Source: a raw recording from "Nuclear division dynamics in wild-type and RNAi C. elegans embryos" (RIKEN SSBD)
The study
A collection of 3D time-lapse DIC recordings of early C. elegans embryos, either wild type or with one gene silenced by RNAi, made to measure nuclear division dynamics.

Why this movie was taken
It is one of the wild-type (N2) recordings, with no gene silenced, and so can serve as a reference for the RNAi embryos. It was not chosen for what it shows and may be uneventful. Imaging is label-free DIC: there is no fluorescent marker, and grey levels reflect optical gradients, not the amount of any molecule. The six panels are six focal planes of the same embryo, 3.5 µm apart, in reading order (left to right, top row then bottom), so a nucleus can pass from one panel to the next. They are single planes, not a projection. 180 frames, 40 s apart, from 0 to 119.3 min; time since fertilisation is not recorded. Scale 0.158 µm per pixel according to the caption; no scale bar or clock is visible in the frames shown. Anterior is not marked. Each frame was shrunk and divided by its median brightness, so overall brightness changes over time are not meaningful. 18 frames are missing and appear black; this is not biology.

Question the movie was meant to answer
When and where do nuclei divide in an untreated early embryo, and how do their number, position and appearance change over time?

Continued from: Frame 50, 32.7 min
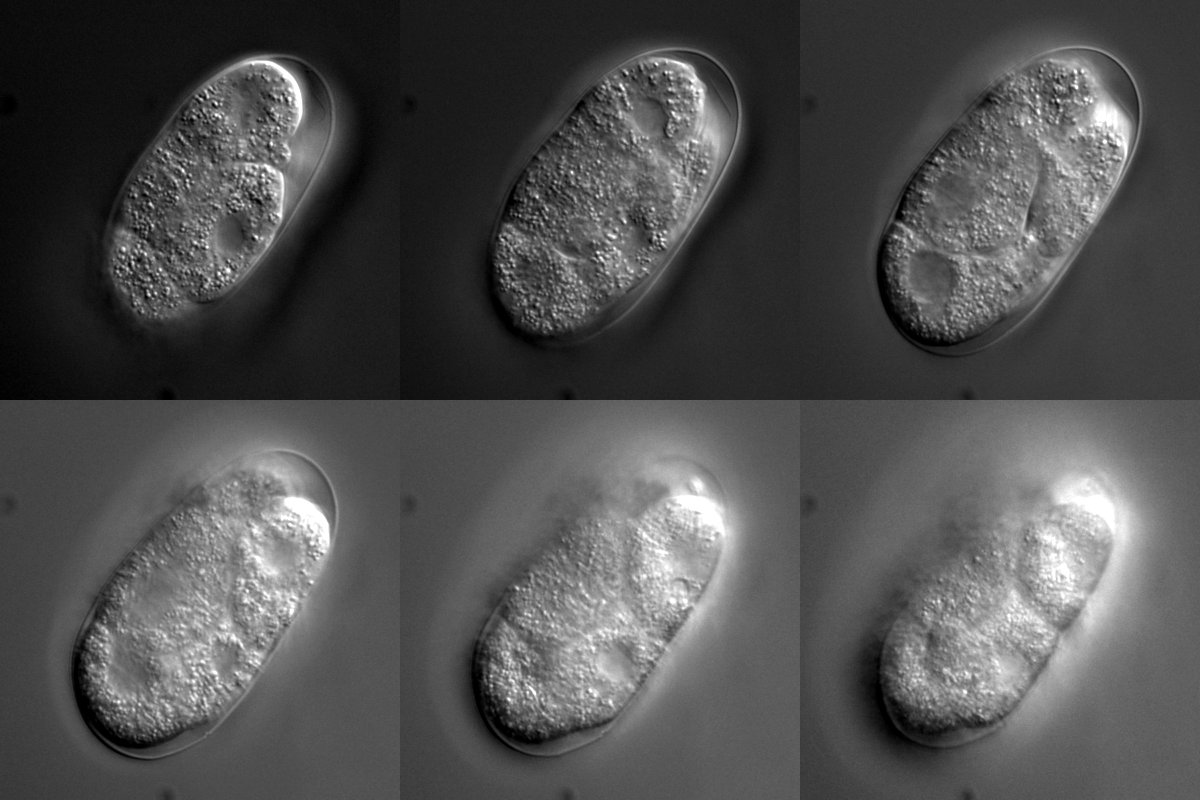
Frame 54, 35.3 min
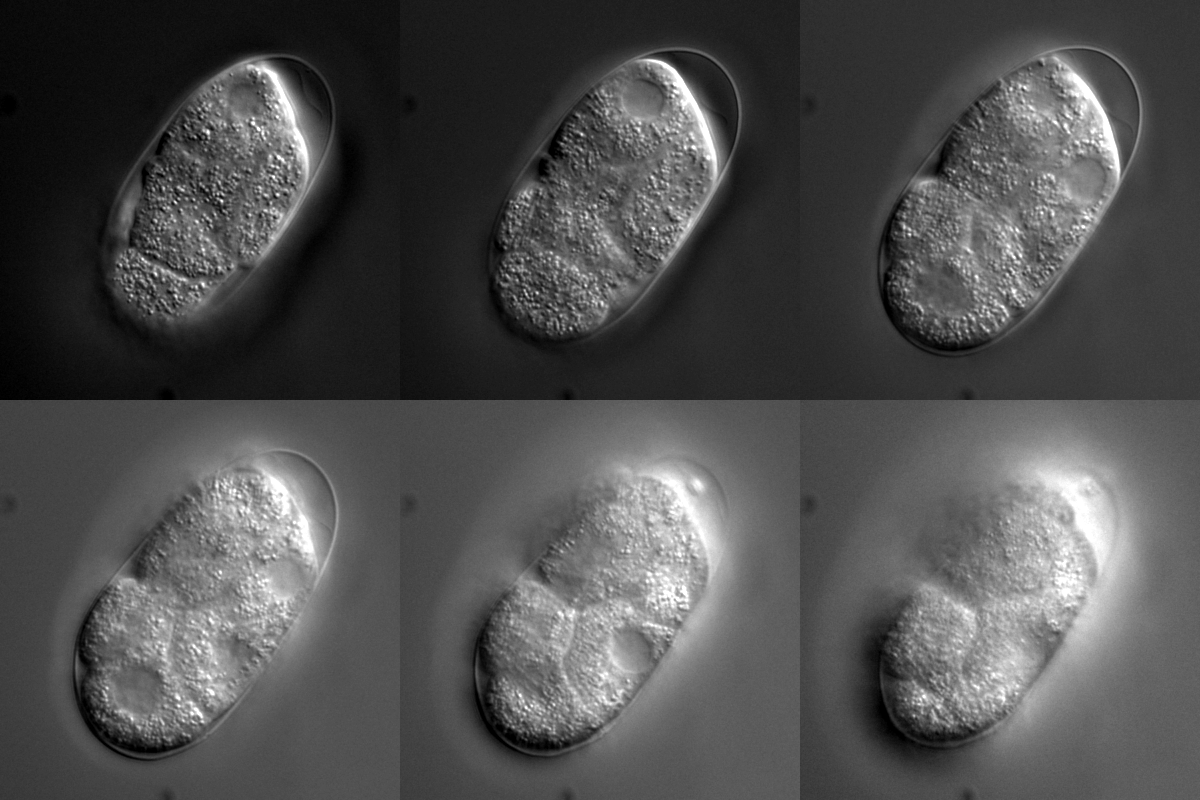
EMS is dividing along the anteroposterior direction, taking the embryo from six cells toward seven. Its flank began to notch by 34.7 min. By 35.3 min the notch is deep in planes 3–6, and in plane 5 it meets a boundary that runs inward to a junction with the deep posterior AB granddaughter, probably ABpr. The anterior part is probably MS and the part beside P2 is E. This geometry fits the spindle axis expected from P2's Wnt signal, although DIC shows neither the signal nor fate, and no clear anaphase figure was resolved. Full separation is not proven.

P2 still has a distinct nucleus in planes 3–4, so it lags EMS. Three AB-granddaughter nuclei are now sharp discs: ABal's in planes 1–2, ABar's in plane 3 and ABpr's in plane 5, consistent with nuclear growth in interphase. ABar's was clearest in plane 4 earlier, so this cell has probably moved shallower as the AB cells repacked. ABpl's nucleus has left clear view in plane 1. The cleft between the shallow AB daughters has smoothed, probably through relaxing tension and adhesion.

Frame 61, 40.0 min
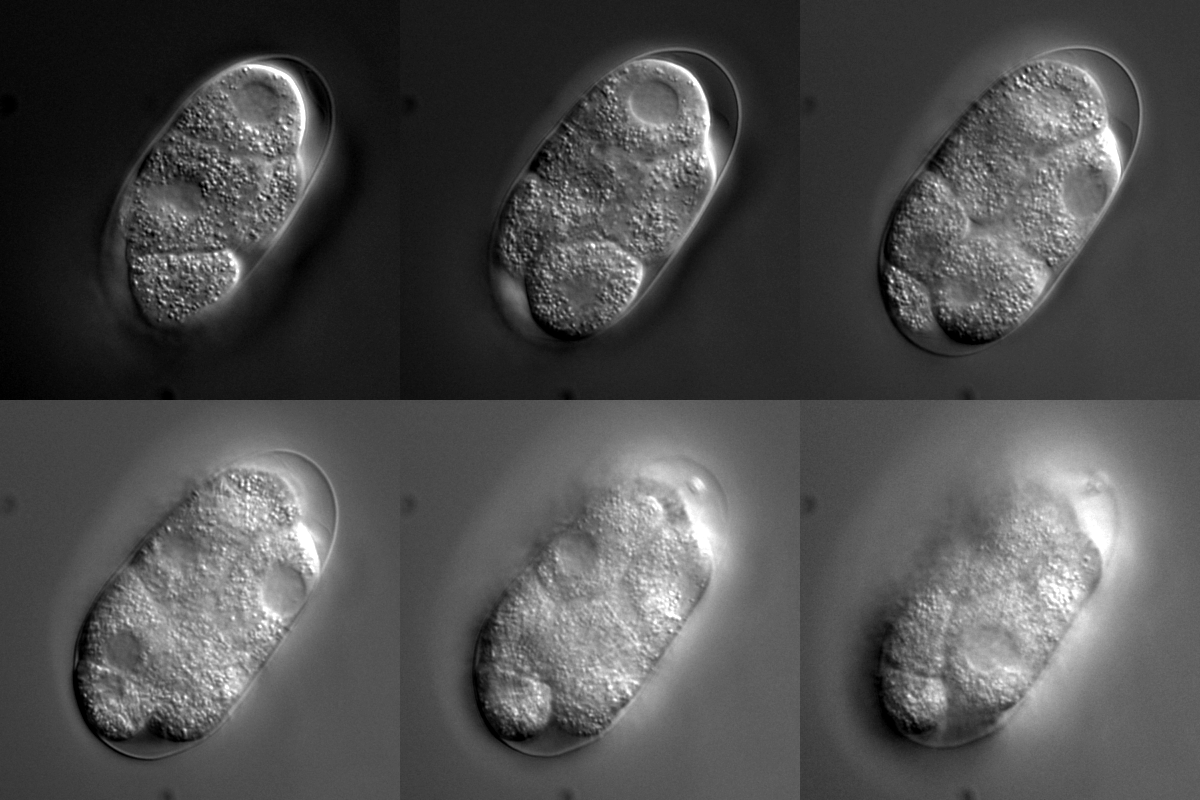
P2 has divided unequally, which with EMS's division brings the embryo to eight cells. P2's nuclear outline faded around 36.0–36.7 min and its clearing broadened across the rounded cell by 37.3 min. By 38.7 min a small cell lay beside a larger one, so the furrow passed within about a minute and a half. The smaller, beside E in planes 3–6, is probably germline P3; the larger, in planes 1–4, is probably C. In other work, P2 reverses its polarity so that P3 forms next to E, and this layout fits. The cleft between them persists in plane 4, with fluid at the posterior pole.

MS and E have probably separated: distinct nuclear discs now lie in plane 5 (MS) and plane 4 (E), and their flank notch has largely smoothed, presumably as tension fell and adhesion spread. C shows a re-forming clearing in plane 3; P3's nucleus is not clear.

ABal, ABar and ABpr keep sharp interphase nuclei, ABpr's now in plane 6, so the next AB round has not visibly begun. ABal and ABar bulge more separately, perhaps an early rise in cortical tension.

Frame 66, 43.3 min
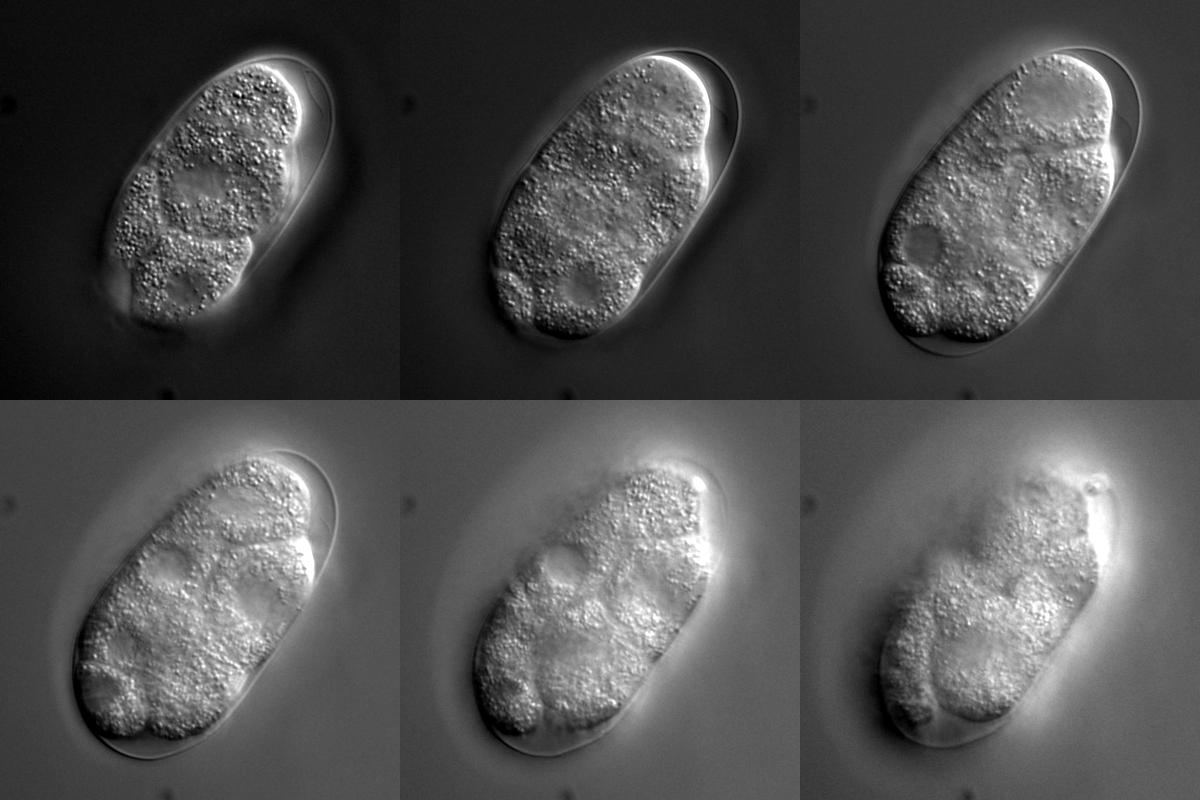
The four AB granddaughters are entering mitosis almost together, starting the 8-to-12-cell round while the other lineages lag. ABal, ABar and ABpr still had recognisable discs around 41.3–42.0 min. By 42.7–43.3 min their rims have dissolved into granule-streaked clearings, as expected when the envelope becomes permeable. ABpl's clearing, back in view in plane 1, is similarly ragged. This near-synchrony fits shared inheritance of AB's fast-cycling cytoplasm. No AB furrow is visible, so anaphase is not established.

MS and E keep compact, sharp nuclei, and C's re-forming clearing has become a distinct disc with interphase growth. P3 shows only a faint clearing, in plane 4.

The cells also shifted in depth: MS, E and C nuclei each moved about one plane shallower, and ABal and ABar moved deeper. That opposing pattern suggests the embryo rolled about its long axis within the shell, although cell rearrangement could contribute. The C–P3 cleft has shallowed, probably as tension relaxes and adhesion spreads.

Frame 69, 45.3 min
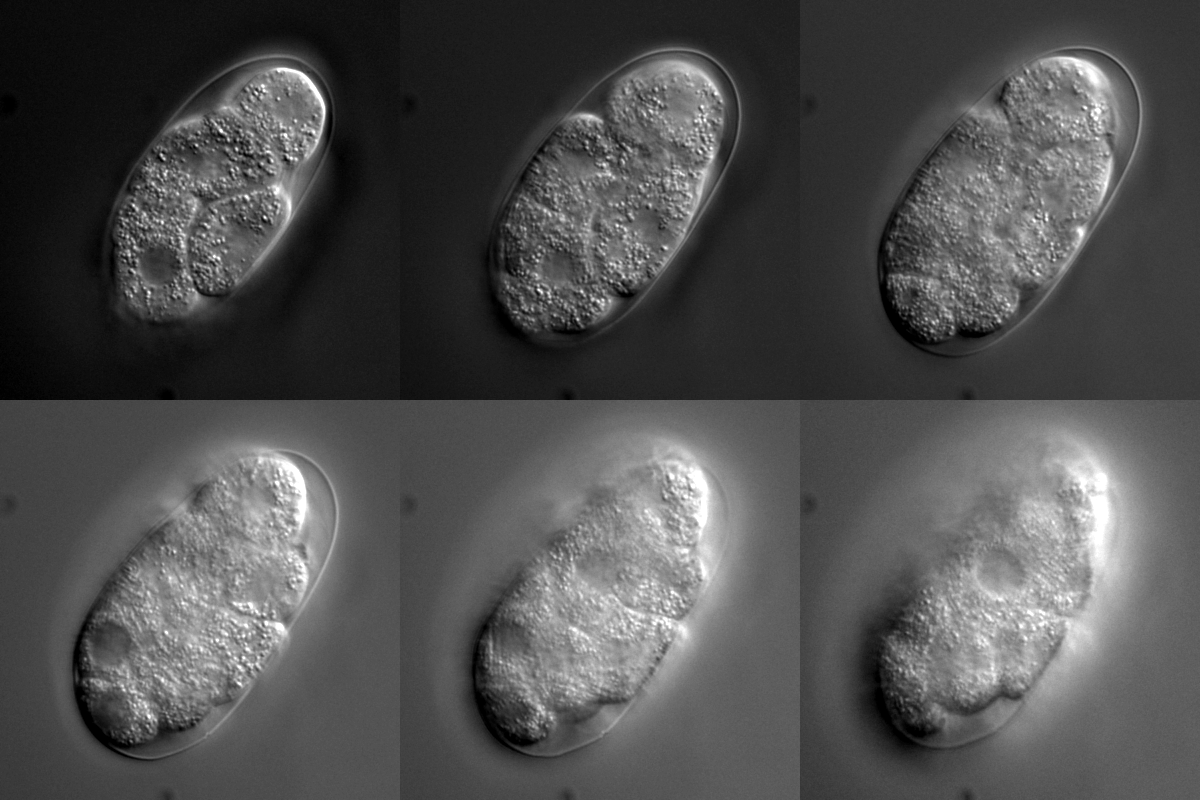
The AB granddaughters have moved from mitotic entry into division, taking the embryo from eight cells toward twelve while MS, E and C stay in interphase. ABpl's clearing broadened across the cell by 44.0 min, probably in anaphase. By 45.3 min continuous boundaries enclose a wedge-shaped cell beside C in planes 1–2, probably an ABpl daughter, with a small clearing that may be a re-forming nucleus. Seams in planes 4–5 and a newly lobed margin on deep ABpr in plane 6 suggest furrowing there too. ABal-derived cytoplasm has bulged into planes 1–2 with a clearing, but all four closures are not proven.

The embryo has also rearranged abruptly since 44.0 min. C's nucleus rose to plane 1 and shifted toward E's flank, E's sank to plane 4, and MS's sank to plane 6 while moving inward. This pattern fits a roll about the long axis, with E and MS reversing their previous depth shift. Dividing AB cells pushing against the rigid shell may drive it, although local repacking probably contributes.

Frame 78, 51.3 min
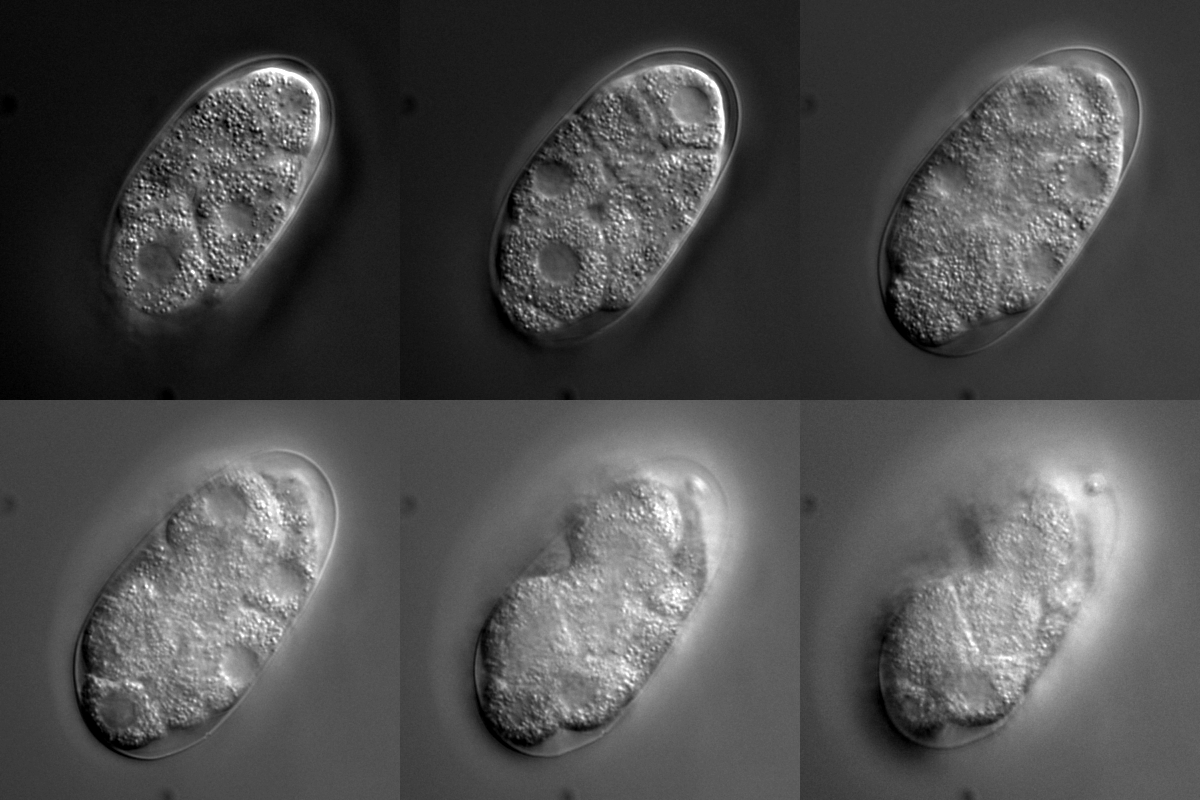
The AB lineage has completed its round, bringing the embryo to about 12 cells, and MS and E are probably now entering mitosis. Small clearings in the AB daughters from 46.7 min became sharp discs by 51.3 min. At least seven can be traced through planes 1–6, near the expected eight, with nuclear envelopes re-formed and growing. The outer clefts between these cells flattened in planes 1–3, probably as cortical tension fell and adhesion spread.

MS and E both had distinct nuclei in plane 5 at 48.0 min. MS's was indistinct by 49.3 min, while E's large disc persisted, and neither is clear at 51.3 min. MS may therefore lead slightly, but depth shifts could contribute and no anaphase is resolved. A deep notch has opened in planes 5–6 between the anterior AB cells and the MS/E region, probably from mitotic rounding.

C and P3 lag: C's nucleus merely moved from plane 1 toward plane 2, staying sharp, and P3's is now a distinct disc in plane 4.

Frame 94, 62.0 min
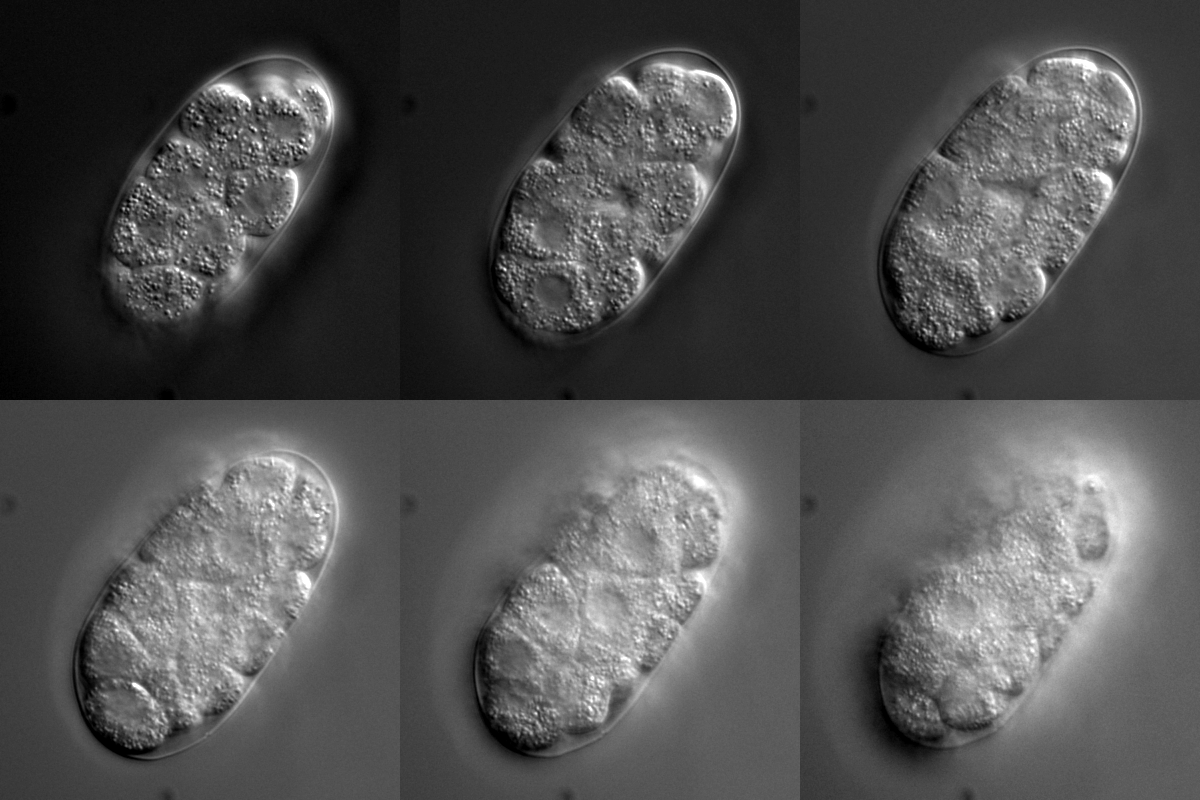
The AB lineage is beginning another division, its cells leaving interphase almost together, after MS, E and then C divided. The long seam in planes 5–6 is the boundary between E and MS, which kept the same place and tilt from about 46 to 52 min, while both cells had interphase nuclei and then lost them. New partitions came later: by 53.3 min a flank notch and a seam across the embryo had formed in planes 5–6, sharper by 54.7 min, and support division of MS and E, taking the embryo to about 14 cells.

C followed. Its nucleus became a large oval in plane 2 by 54.7 min, its clearing stretched lengthwise by 55.3–56.0 min and its flank notched by 56.7 min. A rounded posterior daughter was set off by 57.3 min and a nucleus was re-forming there by 58.7 min, giving about 15 cells.

The superficial AB cells kept large nuclei through 58.7 min, whose rims softened by 60.0 min; most discs were gone by about 61 min. By 62.0 min smaller, deeply lobed cells occupy planes 1–3, consistent with mitotic rounding and furrowing, though not every closure is proven. Completion would give 23 cells. Sharp discs in planes 5–6 are probably MS or E daughters in interphase. P3's nucleus remains distinct in plane 4, so the germline still lags.

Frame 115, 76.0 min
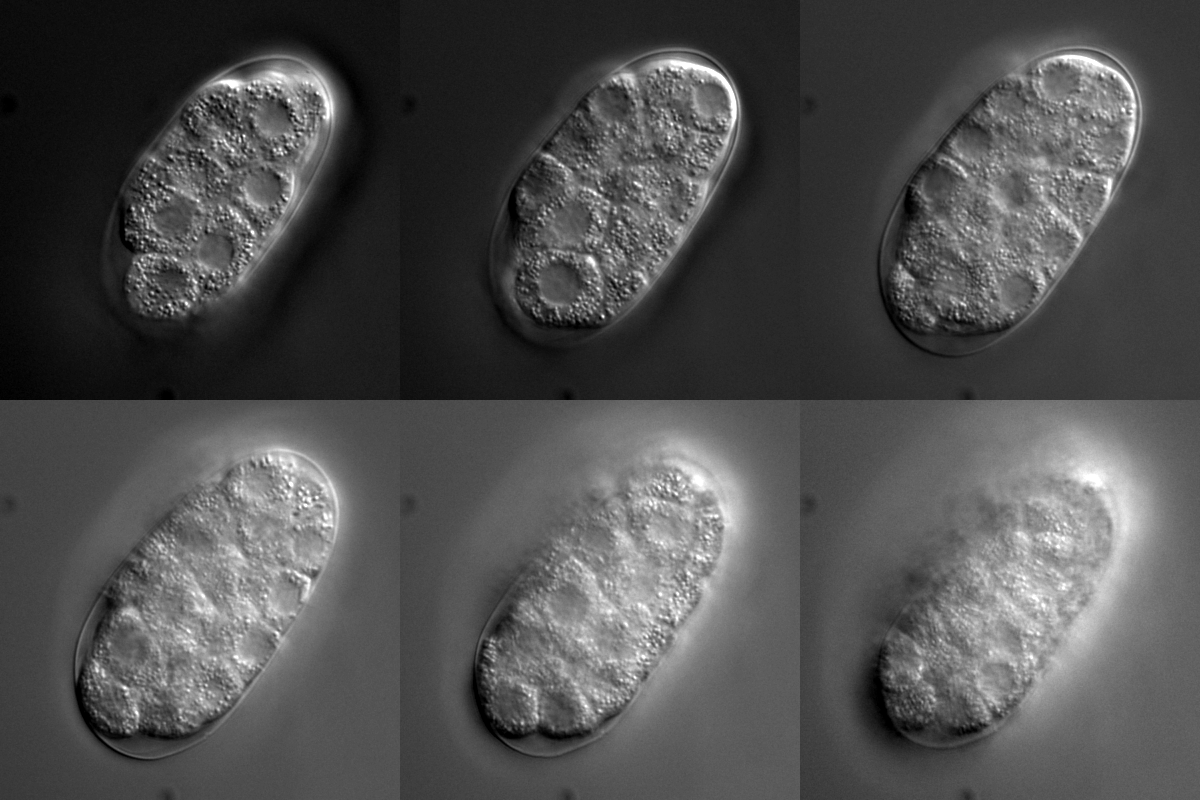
The AB lineage has largely completed its 8-to-16-cell round and is back in interphase, while at least one deeper cell has gone through its own later division. By 66.6 min smooth discs were reappearing in the superficial AB cells, and by 76.0 min several have broadened and their outer clefts have flattened in planes 1–2, consistent with nuclear growth and renewed adhesion after mitosis.

In plane 5 a deep anterior cell, probably an MS daughter, kept a sharp nucleus through 69.3 min, lost its outline by 71.3 min, and was flanked by a deep notch at 73.3 min. A smaller disc nearer the anterior end by 76.0 min is probably a re-formed daughter nucleus. A neighbour closer to the posterior, perhaps an E daughter, still has a disc. In other work, E daughters pause to ingress; no ingression is resolved here.

P3's nucleus stayed visible in plane 4 until about 72 min. A clearing then lay slightly further forward in the same posterior lobe, in planes 4–5, through 76.0 min; it could be P3's shifted nucleus or a daughter's. The cleft in plane 5 separates this lobe from a neighbour that has had its own nucleus since about 65 min, so it is not P3's furrow. P3's division into P4 and D is therefore not resolved. The total is probably in the mid-twenties. The large posterior nucleus in plane 2, probably a C daughter's, remains in interphase.

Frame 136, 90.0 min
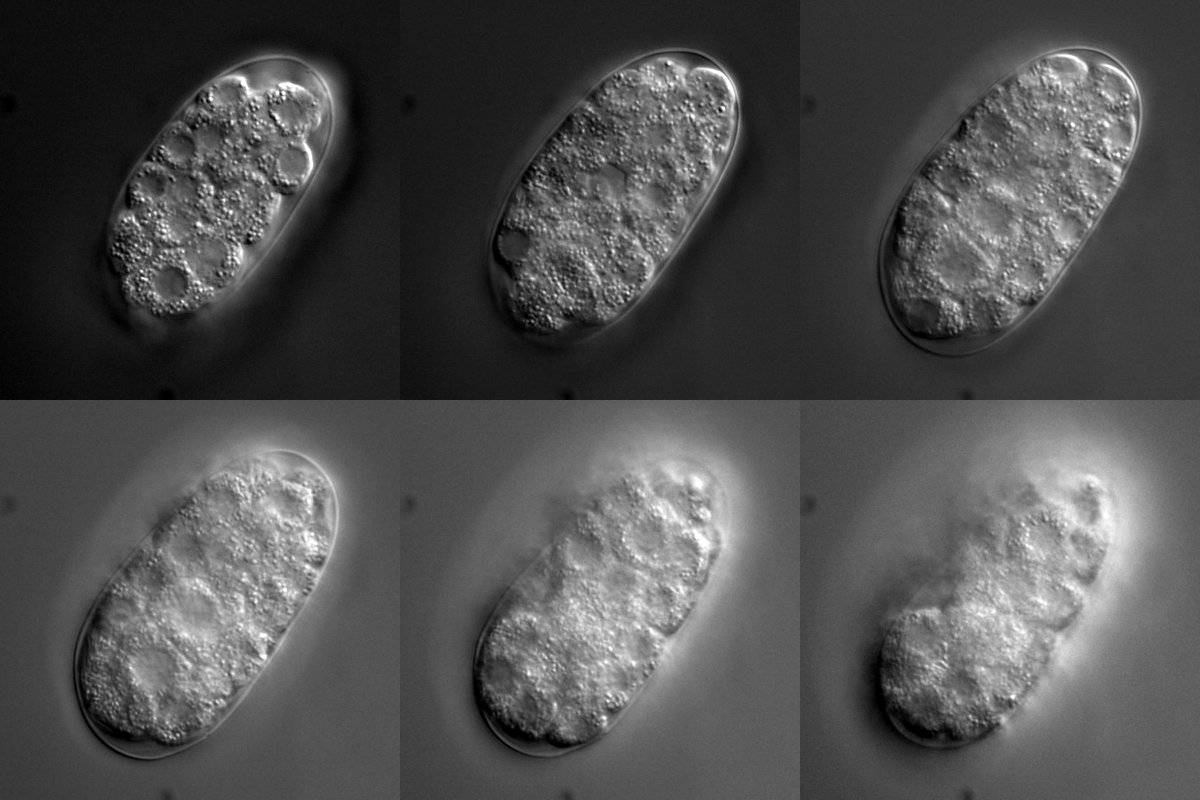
The AB lineage has probably gone through most of its 16-to-32-cell round, after the C daughters divided, while two deep cells stayed in interphase and moved inward. The large posterior nucleus in plane 2, probably a C daughter's, blurred by 78.6 min, and deep clefts opened around that cell by 80.6 min before flattening again. Many superficial AB cells kept large discs until about 82.6 min. They then bulged and became lobed at 85.3–88.0 min, and by 90.0 min plane 1 shows smaller cells with smaller nuclei, as expected without growth between divisions. Not every closure is resolved; completion would bring the embryo to roughly 44 cells.

Large discs persist in planes 3–4 of the central-posterior interior. They are probably Ea and Ep, whose nuclei lay nearer planes 4–5 before. That suggests ingression, the start of gastrulation; in other work it depends on apical myosin contraction during a lengthened cell cycle. The deep indentation in planes 5–6 could mark the ingression site, but AB rounding or rolling of the embryo could produce both changes.

